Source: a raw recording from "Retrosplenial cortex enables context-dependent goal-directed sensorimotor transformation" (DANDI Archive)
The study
Thirsty head-fixed mice lick for water after a brief whisker deflection, rewarded only during one of two background noises; licking after a tone is always rewarded. The authors ask how context changes cortical activity flow from sensation to movement.

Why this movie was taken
It is one of many sessions in which a blue laser is aimed at one cortical site per trial, here to excite inhibitory neurons (VGAT-ChR2 line inferred). Awake mouse PB188; widefield dF/F of left dorsal cortex through the skull; jRGECO1a, brighter means more population calcium, cells unresolved. Anterior right, lateral up, midline along the bottom; top right is outside the brain. Four 5 s trials are joined, so the picture jumps at 5, 10 and 15 s; 0.1 s per frame (5 raw frames averaged). Pink noise (whisker rewarded). Laser (x from left, y from top): 1-2 s (38%, 74%), no stimulus; 6-7 s, same site, whisker deflection at 6.0 s, first lick ~6.3 s, water; 11-12 s (61%, 46%), no stimulus; 16-17 s, control site off the left edge, no stimulus. No lick response in no-stimulus trials. Limits: each pixel's 25th percentile subtracted; no haemodynamic correction; a bright spot under the laser is artefact; other movements unlisted.

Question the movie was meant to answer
Does cortical fluorescence change around the laser, whisker deflection and licking, where and when, and does it differ between trials?

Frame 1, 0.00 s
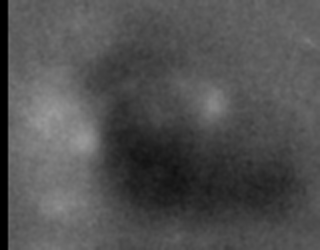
Millions of excitatory and inhibitory neurons across the left dorsal cortex are being followed together through jRGECO1a, whose fluorescence rises as spiking and synaptic input bring calcium into cell bodies and neuropil. Visual and retrosplenial areas lie posteriorly, whisker and other body-map areas more laterally, and motor cortex anteriorly. From other work, a whisker deflection reaches barrel cortex through brainstem and thalamus, spreads to whisker motor cortex within tens of milliseconds, and, if the animal responds, is followed by broader activity as tongue and jaw circuits drive licking. The experiment tests which areas this chain needs: blue light should drive ChR2-bearing GABAergic neurons, which then silence nearby pyramidal cells.

At this moment, one second before the first laser pulse and without a stimulus, the cortex is awake and unevenly active. Calcium is higher in posterior, probably visual and adjoining, cortex and in a small lateral frontal or sensorimotor patch, and low across medial central-to-frontal cortex. The laser is off, so that patch is not its artefact. This pattern probably reflects spontaneous activity or unlisted movement, although uncorrected blood volume could contribute. With each pixel referenced to its own low percentile, dark means near or below that baseline, not silent.

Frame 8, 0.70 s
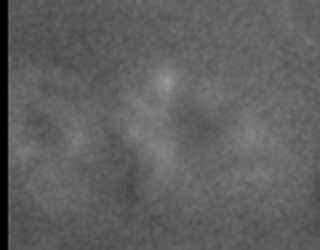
The cortex reorganises its spontaneous activity within a few hundred milliseconds, with no laser or whisker stimulus. The lateral frontal or sensorimotor patch peaks in place at about 0.1 s and has nearly faded by 0.5 s, as expected from a brief local burst followed by calcium clearance. The calcium trough first deepens in central-lateral, probably somatosensory, cortex at 0.2 s while posteromedial, probably retrosplenial, cortex rises. Medial and frontal areas recover by 0.4 s and the lateral trough fills last, so regions regain activity at different times. At 0.6 s a new focus appears in lateral cortex, perhaps whisker or another body-map area, with a weaker strip running medially; both persist, dimmer, at 0.7 s.

Such fast, region-specific changes favour neuronal activity over slow blood-volume drift, although an unlisted whisker or body movement could drive them. They also set the bar for the coming laser pulse: its effect must be distinguished from comparably large spontaneous swings.

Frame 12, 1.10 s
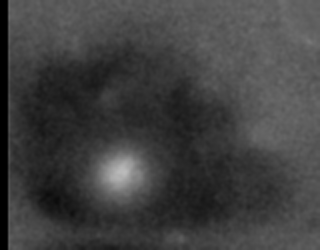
Much of the left dorsal cortex abruptly loses calcium as the laser comes on, consistent with ChR2-driven GABAergic neurons silencing pyramidal cells. Just before, spontaneous activity was still shifting: at 0.9 s the lateral focus dimmed and elongated, a second focus appeared behind it at barrel cortex, and posterior, probably visual, cortex rose. At 1.0 s activity falls centrally and medially while the laser artefact has only about a fifth of its later size, so the fall may have started before much light had acted. By 1.1 s the trough extends from posterior cortex into medial frontal cortex, sparing much of lateral frontal cortex; a faint remnant of the second focus persists within it.

The bright spot is artefact, so activity directly beneath it is unreadable. Inhibition acts within milliseconds, and jRGECO1a can lose half its signal in 0.11-0.18 s (Thy1 mice, PMC6181368), so calcium clearance and indicator kinetics probably shape this roughly 0.1 s drop, which is fast for a blood-volume response. The loss is about as deep as the 0.0 s trough (near -3%) but far broader, covering over half of the visible cortex against about a quarter then. Remote areas may be losing excitatory drive, though light spread, a spontaneous swing or movement could contribute; the control-site trial will help test this.

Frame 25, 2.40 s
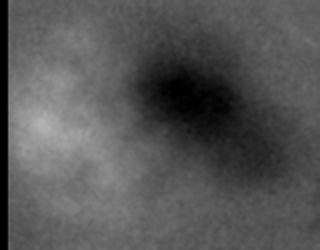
Posterior, retrosplenial and whisker motor cortex recover promptly as inhibition is lifted, while tongue/jaw and anterolateral motor cortex stay low. The laser-period loss was not steady: tongue/jaw cortex partly recovered by 1.3 s, fell again by 1.5 s, and the loss was widest near 1.9 s, when it covered over 80% of the visible cortex. The deepest trough lay in somatosensory cortex, away from the laser, and began easing posteriorly by 2.0 s with the artefact still present.

Local GABA release alone explains this poorly: tongue/jaw cortex is about 3 mm from the target, whereas in other work silencing through GABAergic neurons weakens over roughly 1 mm or more, partly by withdrawing excitation from neighbours (PMC6892606). A spontaneous state change or unlisted movement probably contributed, and blood volume could add a slower component.

By 2.2 s, with the laser off, retrosplenial and whisker motor cortex are back near baseline and calcium is raised near the former laser site; by 2.4 s the peak is farther posterior, probably in visual cortex. Pyramidal cells released from inhibition may be rebounding, as they do for hundreds of milliseconds in other work (PMC6892606). Blue light can transiently brighten jRGECO1a, but that fits the later posterior peak less well. The oblique trough from tongue/jaw somatosensory to anterolateral motor cortex persists and broadens slightly, so it outlasts the laser.

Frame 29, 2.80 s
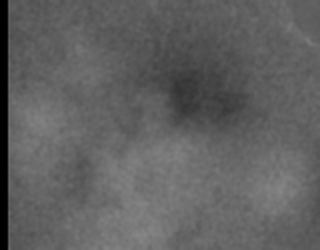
Tongue/jaw and anterolateral motor cortex now escape their long low-activity state, mostly in a rapid step between 2.6 and 2.8 s. Activity first returns along the trough's medial edge, where a focus in probably limb or trunk sensorimotor cortex sharpens by 2.6 s, then softens into a broader medial band. Anterolateral motor cortex switches from trough to modest peak within about 0.2 s, leaving only a shallow remnant in tongue/jaw somatosensory cortex.

Posterior cortex loses most of its raised calcium over the same interval, and a small posteromedial area dips, so activity is redistributed rather than rising everywhere.

GABA release driven by ChR2 should end within tens of milliseconds of laser offset, so a recovery starting over half a second later is unlikely to be direct release from inhibition. Returning recurrent or thalamic drive, a spontaneous state change, or an unlisted movement is more plausible. Blood volume alone would probably not reverse the frontal signal this fast.

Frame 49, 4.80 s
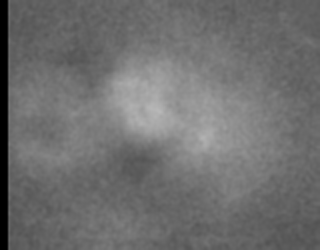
The cortex, more than a second after the laser has ended and with no stimulus, runs through large regional swings, so its ongoing activity has not settled to a quiet baseline. Tongue/jaw somatosensory cortex fills its trough by 3.1 s and bursts by 3.5 s together with posterior, probably visual, cortex. Between 3.6 and 3.7 s both collapse as most of the cortex drops together, nearly as much in 0.1 s as at laser onset. Visual cortex then sinks into a trough at 4.1 s while a focus brightens in neighbouring somatosensory cortex. The trough's sharp anterior edge suggests that neighbouring areas follow different inputs.

By 4.5 s most regions are near even; by 4.8 s a strong focus occupies somatosensory cortex between the whisker and tongue/jaw areas, with a weaker one anteromedially in probably limb or trunk sensorimotor cortex and a haze toward frontal cortex. Shared thalamic and recurrent drive, or unlisted whisking or body movement, could explain this.

A light-free drop can therefore be as abrupt as the one at laser onset, which weakens speed as evidence for inhibition. Breadth still separates them: the 4.1 s trough covers about a tenth of the cortex, against over four fifths late in the laser period.

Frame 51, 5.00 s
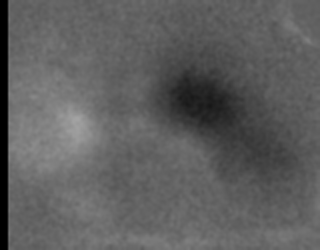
The cortex ends the first trial with its somatosensory burst subsiding. Between 4.8 and 4.9 s the large focus loses nearly half of its calcium rise, while the smaller one in probably limb or trunk sensorimotor cortex loses little, so the two populations are not simply rising and falling together.

The 5.0 s pattern belongs to a new trial, so the step from 4.9 s is not a biological transition. This trial begins with strongly unequal activity: a deep trough runs from tongue/jaw somatosensory into anterolateral motor cortex, while a posterior, probably visual, focus is raised. Neither laser nor whisker deflection is due for another second, so this trial's manipulation cannot have caused it. Low recurrent or thalamic drive is plausible, perhaps while the mouse sits quiet between licks; in other work tongue/jaw cortex is transiently suppressed when mice hold back a lick (PMC8285666). Blood volume could contribute.

The trough resembles the oblique one that outlasted the laser in the first trial, suggesting a recurring orofacial network state and further weakening a laser-specific reading of that one. The coming whisker response must be judged against this starting state.

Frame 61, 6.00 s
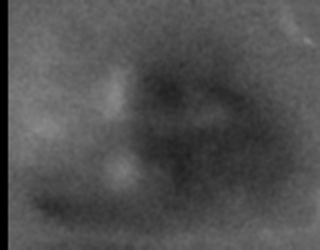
The cortex enters this trial's laser and whisker period with a renewed fall in activity over central, frontal and posteromedial areas, one that begins before either event. Its spontaneous pattern was changing quickly. The tongue/jaw trough deepened to about -4% by 5.3 s as a second one opened in far posterior, probably visual, cortex. The posterior trough filled by 5.5 s; the tongue/jaw one nearly filled by 5.6 s, reopened at 5.7 s and filled again at 5.8 s, probably as thalamic or recurrent drive fluctuated.

Limb and retrosplenial cortex are already falling at 5.9 s and are lower still at 6.0 s. The round focus at the laser site is artefact and is only starting to appear, so ChR2-driven inhibition cannot have started this fall; a spontaneous change of state or movement is more likely, and any inhibition would add to it.

No distinct whisker response is visible yet. The narrow lateral focus lies at barrel cortex, but it peaked at 5.9 s, before the deflection, and is now fading. This frame captures only about the first 0.1 s after deflection, so it cannot show that sensory input was blocked.

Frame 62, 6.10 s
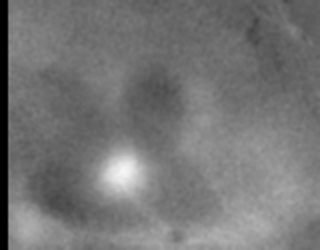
The frontal and medial cortex rapidly regains activity after the whisker deflection, about 0.2 s before the first recorded lick. Anterolateral and whisker motor, tongue/jaw, limb and retrosplenial cortex each gain about 3-4% in one 0.1 s step, and the central trough shrinks to a patch between the whisker and tongue/jaw somatosensory areas. This is consistent with whisker input recruiting sensorimotor circuits, including early lick preparation or whisker movement. Structures along the midline begin to shift in the same frame, so the mouse is probably already moving, and movement-related activity or brain motion could supply part of so broad a step. At the same stage of the first trial, with the same laser site but no deflection, frontal cortex fell instead.

Barrel cortex shows no clear new response: its earlier focus goes on fading and posterior cortex loses a little calcium. In another recording of this mouse, with the laser at the control site, barrel cortex rose with a deflection that was followed by a lick, so inhibition may be blunting it here, but single trials cannot show this. Low activity persists beside the laser artefact, compatible with local inhibition, but that posteromedial trough was already present.

Frontal activity recovers with the laser still on, so this pulse does not hold frontal cortex down.

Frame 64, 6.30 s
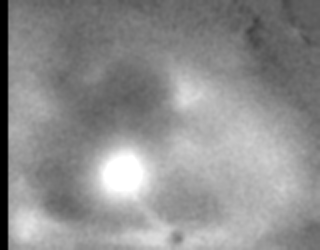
The sensorimotor and frontal cortex is ramping up as the mouse starts to lick. By 6.2 s calcium has risen across medial and frontal cortex, before the ~6.3 s lick, so some activity precedes tongue contact, as expected if tongue and jaw motor circuits were being recruited. By 6.3 s the rise is stronger and broader frontally, and a focus sharpens at the trough's anterior edge, in tongue/jaw somatosensory cortex, while a more medial one, probably limb, blends into its surroundings. Returning sensation from the moving jaw and tongue probably contributes; arousal and brain motion could as well, since midline structures keep shifting.

The central trough moves back toward barrel cortex rather than filling, and barrel calcium keeps slipping while its anterior neighbours rise. The posteromedial trough partly fills, so low activity near the laser is not absolute. Local inhibition evidently did not prevent licking or frontal recruitment.

Anterolateral motor cortex gains about 6% from 6.0 to 6.3 s; at the same stage without a stimulus it stayed below baseline, so the laser alone does not explain this rise. In another recording of this mouse a tone followed by licking raised the same tongue/jaw, frontal and limb areas, so the pattern may report the lick response rather than the whisker itself.

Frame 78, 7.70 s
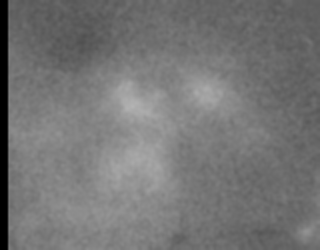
The posterior and central cortex is released from its low-activity state as the laser ends, while the lick-related frontal rise subsides. By 6.4-6.5 s tongue/jaw and frontal cortex had strengthened, as expected if licking and its sensory return recruited them. Meanwhile barrel and posteromedial cortex around the laser site slipped to just below baseline by 6.9 s, though frontal calcium was already falling. Licks after the first are not listed, so whether licking was slowing is unknown.

From 7.0 to 7.1 s, as the laser goes off, barrel, retrosplenial and limb cortex each jump by about 2-3%, and by 7.2 s a broad rise, wider than the artefact and extending anteriorly into limb cortex, surrounds the former laser site. It mostly decays by 7.5 s. This repeats the prompt refilling of retrosplenial and posteromedial cortex after the first pulse and fits release from inhibition with pyramidal rebound, known to last hundreds of milliseconds (PMC6892606); lingering jRGECO1a photobrightening may add to it at the site itself. The offset-locked refilling supports inhibition here better than the onset did.

By 7.7 s a focus occupies the former trough, in barrel cortex, beside the one in tongue/jaw somatosensory cortex, perhaps reflecting continuing orofacial movement.

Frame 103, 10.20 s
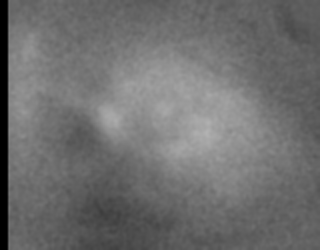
The cortex goes through a large, laser-free burst more than two seconds after the first lick. Calcium sinks almost everywhere by 8.1 s, then rises strongly by 8.5 s in probably limb or trunk sensorimotor cortex and in posterior, probably visual, cortex. It spreads across central areas by 9.0 s, fades medially by 9.4 s, and by 9.8 s breaks into visual, somatosensory and oblique lateral-frontal foci as posteromedial cortex empties. Body movement and arousal, perhaps with continued licking, could drive this, but the unrewarded first trial also had late bursts, so it is not clearly reward-related. A vessel-like line brightens at the lateral edge from 9.0 s, so blood-volume change or brain motion may contribute.

The 10.2 s pattern belongs to the third trial. Frontal and central sensorimotor cortex starts raised and posteromedial, probably retrosplenial, cortex low, nearly the reverse of the second trial's start. Because this trough lies near the former laser site without light, low activity there is not by itself evidence of inhibition.

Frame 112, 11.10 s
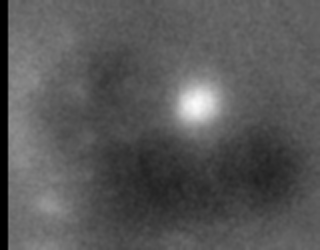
The medial and frontal cortex collapses into a deep low-activity state as the laser comes on, now aimed at tongue/jaw somatosensory cortex. This fall starts from a fairly even baseline: a round trough between the whisker and tongue/jaw areas at 10.4 s had filled by 10.8 s, and a visual-cortex burst, strongest near 10.6 s, was narrowing.

Retrosplenial, posteromedial and limb cortex are already dropping by 1-2% at 10.9 s, before the laser, and calcium is lower still medially at 11.0 s. By 11.1 s two deep troughs occupy medial central, probably limb, and anterolateral motor cortex, while far posterior cortex stays relatively active.

Activity falls around all three laser onsets, but each fall begins before the light or while it is barely on, so the early part could be a change of state shared by these moments. What follows, a further 1-2% loss over central and frontal areas within 0.1 s, is more easily linked to ChR2-driven inhibition. The deepest loss again lies outside the artefact, mainly medial to it, so silenced pyramidal cells may be withdrawing excitation from connected areas. The frontal loss from two sites could instead reflect light spread or a reaction to seeing the light, which the control site should help separate.

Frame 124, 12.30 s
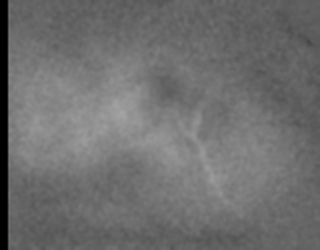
The sensorimotor cortex sinks into its deepest sustained low of this trial and escapes as the laser ends. The initial loss eases slightly by 11.3 s, then deepens by 11.5-11.7 s into a crescent from barrel cortex through medial limb cortex to anterolateral motor cortex, wrapping the posterior and medial sides of the tongue/jaw laser site. Visual and retrosplenial cortex join it only for single moments, as at 11.4 s. Lateral frontal cortex is largely spared, so symmetric light spread alone fits poorly; silenced pyramidal cells may be withdrawing drive from connected areas. The slow deepening suggests network or blood-volume contributions beyond direct GABA action.

The frontal arm eases by 11.9 s, before offset, but most of the crescent disappears by 12.1 s, strengthening the case for laser-linked inhibition. Posterior, probably visual, cortex briefly stays low, then joins a raised band with somatosensory cortex by 12.3 s. This may be network rebound, movement or a spontaneous burst. The light artefact has itself faded by then and the former laser site has no peak, so photobrightening does not explain the band. A branching vessel-like line emerging there suggests vascular change or brain motion.

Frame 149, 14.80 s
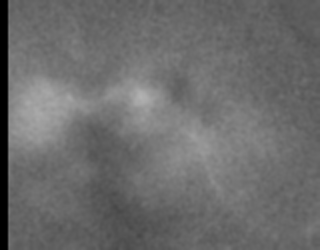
The posterior and somatosensory cortex stays active after the laser ends, with the strongest activity alternating between them. By 12.7 s the rise is concentrated in probably visual cortex and a smaller somatosensory focus. By 13.6 s two adjoining foci dominate, probably in barrel cortex, while visual activity spreads out and weakens. Both regions then fade. Shared thalamic or recurrent drive, or unlisted whisking, could explain this sequence.

Cortex around the former laser site, by contrast, is low at 12.7-13.1 s and largely refills by 13.6 s. Post-laser rebound therefore does not occur at every site; lingering suppression or a vascular change could contribute. The vessel-like line there persists beyond 14.0 s and fades by 14.8 s, in place without a clear dark partner, which favours a slow vascular change over brain motion.

By 14.8 s visual and somatosensory foci have strengthened again around a new trough reaching posteromedial, probably retrosplenial, cortex. With the laser off for 2.8 s, this is probably a spontaneous network state.

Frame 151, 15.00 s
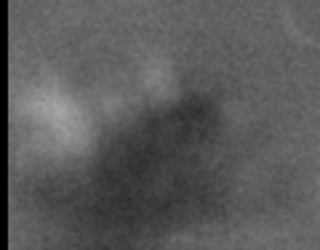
The posterior cortex ends the third trial by losing its burst: between 14.8 and 14.9 s probably visual cortex drops almost to its surroundings and the somatosensory focus softens, while central and lateral frontal, probably sensorimotor, cortex rises modestly. Posteromedial, probably retrosplenial, cortex partly refills with a small focus. This rapid redistribution, long after the laser, fits shifting thalamic or recurrent drive, or unlisted movement.

The 15.0 s pattern begins the control trial, so the step from 14.9 s is not biological. Here tongue/jaw somatosensory, limb and retrosplenial cortex share a trough, while visual cortex stays active beside it, with two weaker foci in lateral somatosensory cortex. With the laser off, this trough covers both earlier target sites, so position alone cannot show inhibition. It is only about half as deep as the laser-period lows of the first and third trials (near -1.7% against -3.5% or lower), so it does not match them in depth. Low drive while the mouse waits quietly, as proposed for the second trial's start, could produce it.

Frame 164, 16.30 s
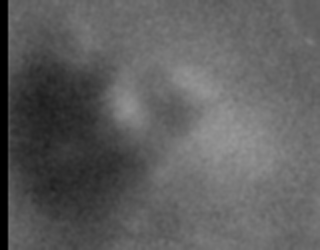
The posterior cortex swings sharply low as the control laser comes on, after already losing its own burst. Tongue/jaw somatosensory cortex had meanwhile held a light-free trough, deepest at 15.1 s and again clear at 15.6-16.0 s. Probably visual cortex burst at 15.6-15.7 s, faded through 15.9 s and was near baseline at 16.0 s, with posteromedial cortex below it, so the decline had begun before much light arrived. A small focus appears at about the same time near auditory cortex, perhaps a response to sound or a spontaneous event.

At 16.1 s probable visual and neighbouring retrosplenial cortex form a deep trough; it largely refills at 16.2 s and returns at 16.3 s. Light from the posterior control site may be reaching ChR2-bearing interneurons, so this site may not be neutral, but such stop-and-start loss is not steady silencing. Mouse visual and retrosplenial cortex can oscillate spontaneously near 5 Hz (PMC12894671), which may set this rhythm; a response to seeing the light or movement is also possible.

Medial frontal cortex does not fall as it did with the first and third pulses. Its sparing argues against a uniform reaction to light and favours site-dependent effects, though state differs between trials. By 16.3 s frontal cortex rises and foci appear in barrel and tongue/jaw somatosensory cortex as the central trough shrinks, perhaps through spontaneous activity or unlisted movement.

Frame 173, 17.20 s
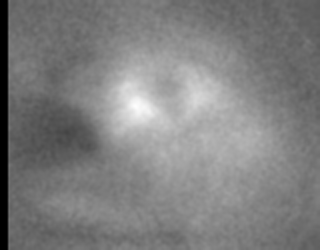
The posterior cortex stays mostly low while the control laser is on, as barrel cortex builds a strong burst beside it. The posterior loss is not a steady clamp: it eases at 16.4-16.5 s, while a sensorimotor-to-frontal arc brightens, deepens at 16.6 s as that arc fades, half-refills at 16.7 s and deepens again at 16.8 s. Posteromedial cortex shows the same alternation, so a rhythm of roughly 4-5 Hz, close to the fastest this sampling can resolve, probably acts on top of any inhibition.

The trough is deepest in posterior cortex at 16.8-16.9 s, toward the laser, and by 17.2 s, after offset, a patch in probably visual cortex has climbed to near baseline but is still clearly below its surroundings. Averaged over the pulse, visual cortex loses about 4% from its level shortly before, and in two other mice of this study it also fell under control-site light without a stimulus. This strengthens the case that the light reaches ChR2-bearing interneurons, although posteromedial, probably retrosplenial, cortex had already begun refilling by 16.9 s.

Barrel cortex rises from 16.8 s, with the laser on, so its burst did not begin as rebound from offset. Tongue/jaw somatosensory and frontal cortex join by 17.2 s. With no whisker stimulus, spontaneous whisking or other unlisted movement could drive this; release from inhibition may add to it.

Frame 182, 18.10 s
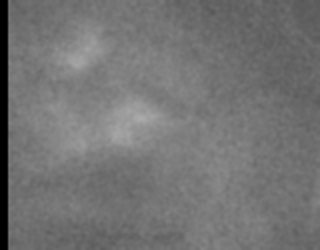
The posterior cortex escapes its low state after the control laser ends: probably visual cortex climbs from about -1.6% at 17.1 s to above +2% at 17.4 s, peaks near 17.6 s and fades by 18.0 s. Most of the recovery comes after offset, supporting laser-linked inhibition. The small overshoot may be rebound, but a posterior rise has followed every pulse, so a response to the light going off, or spreading excitation from barrel cortex, is also possible.

Barrel cortex keeps a strong but contracting focus to 17.6 s, then decays. The tongue/jaw somatosensory focus blurs by 17.4 s as a smaller one appears medially, probably in limb or trunk cortex, and fades by 17.8 s. Activity seems to move between body-map areas, perhaps during an unlisted movement, before drive wanes.

By 18.1 s the cortex is nearly even, with weak barrel activity and a new posterolateral focus in or beside auditory cortex, probably spontaneous.

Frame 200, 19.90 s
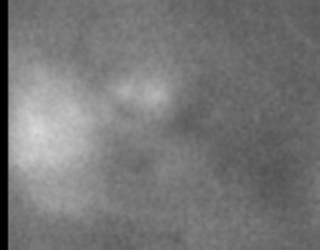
The posterior cortex ends the control trial with a strong swing of its own, more than two seconds after the laser stopped. From a nearly even state at 18.4 s, probably visual and barrel cortex rise by 18.7 s. Activity then shifts forward: barrel and neighbouring somatosensory cortex stay bright at 19.0 s as visual cortex fades. Visual cortex drops briefly to or just below baseline at 19.1 s, rebounds at 19.2 s and drops again at 19.3 s, this time with barrel and posteromedial cortex, while tongue/jaw and central sensorimotor areas stay raised. Within 0.3 s this dip reverses into a burst across visual and somatosensory cortex. By 19.9 s the burst is concentrated in visual cortex, with a small somatosensory focus just anterior to barrel cortex, and frontal cortex is low.

Returning thalamic and recurrent drive, perhaps with unlisted whisking or an arousal change, could cause this; blood volume alone is too slow for dips lasting about 0.1 s.

The alternation without light resembles the rapid flicker seen during the control pulse, so that rhythm is probably intrinsic to visual cortex. These dips are brief and mostly shallow, whereas visual cortex averaged about -1.6% for a whole second under the control light, so they do not explain that longer loss. Single trials still cannot exclude a spontaneous low state.

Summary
The dorsal cortex works as a set of linked areas whose calcium signal follows shared thalamic, recurrent and movement-related drive. ChR2-driven GABAergic neurons should silence nearby pyramidal cells and could withdraw excitation from connected areas, an effect that elsewhere reaches a millimetre or more (PMC6892606).

Activity never settled. Three of four trials opened with light-free troughs (0.0, 5.0, 15.0 s), in differing places. Regional activity fell near each laser onset: widely at 1.0-1.1 s, centrally and frontally at 5.9-6.0 s, medially at 10.9-11.1 s and posteriorly at 16.0-16.1 s. Parts of these falls preceded the light or came while it was barely on. What followed differed: the loss spread over more than 80% of visible cortex by 1.9 s and over 30-40% in the third trial, but only in posterior cortex, intermittently, in the control trial. Areas around or behind the target refilled near offset (about 2.2, 7.1, 12.1 and 17.2-17.4 s); tongue/jaw and anterolateral motor cortex recovered late in the first trial (2.6-2.8 s).

After whisker deflection, frontal cortex rose from 6.1 s, before the first lick at about 6.3 s, strengthened to 6.5 s and was fading by 7.0 s. Signs of movement began by 6.1-6.2 s. Laser-free bursts were comparably large, in limb cortex at 8.6 s and visual cortex at 19.9 s.

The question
Partly. Fluorescence changes around laser onset and offset, and the pattern differs between trials: widespread in the first, a crescent beside the tongue/jaw site at 11.5-11.7 s, posterior at 16.1-17.1 s. Breadth, persistence and offset-locked refilling suggest site-dependent inhibition better than onset speed or local depth, both matched without light (the 3.7 s drop, the 5.3 s tongue/jaw trough). The control site was probably not neutral: visual cortex also fell under it, without a stimulus, in two other mice.

Frontal, tongue/jaw and limb cortex rise between deflection and lick (6.1-6.3 s), but barrel cortex fades rather than responding, and the laser was on. A tone followed by licking raised the same areas in another recording of this mouse, so the rise may report the response rather than the whisker. With one whisker trial, no whisker trial without laser and no second context, the movie cannot separate sensation, licking, inhibition and spontaneous activity, or address context.

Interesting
1. Tongue/jaw somatosensory cortex goes low without light before two stimulus times (5.0-5.7 and 15.0-16.0 s), and stays low after the first pulse. This may be a quiet state while the mouse withholds licking, as orofacial cortex is suppressed in delayed licking (PMC8285666). The troughs are clear, their cause is not. Pre-stimulus maps from many trials, sorted by face and body video and pupil size, would test it.

2. Compact foci recur at or just anterior to barrel cortex without a whisker stimulus at that time (4.8, 7.7, 13.6, 14.8, 17.2 s). Spontaneous whisking or recurring thalamocortical events could drive them. I am fairly sure of the recurrence, not the cause. High-speed whisker video and haemodynamic correction would help.

3. The deepest readable laser-period losses lie beside the target, with lateral frontal cortex spared at 11.5-11.7 s. Lost long-range excitation is plausible; confidence is low to moderate. Test with randomised sites, ChR2-negative mice, masking light and electrode recordings of inhibitory and pyramidal spiking.

4. Visual and posteromedial cortex dip and refill from one 0.1 s sample to the next, with light (16.1-16.8 s) and without (19.1-19.4 s). This may be the spontaneous 5-Hz rhythm of visual and retrosplenial cortex (PMC12894671). Sampling is too coarse to be sure; the unaveraged frames would show it.

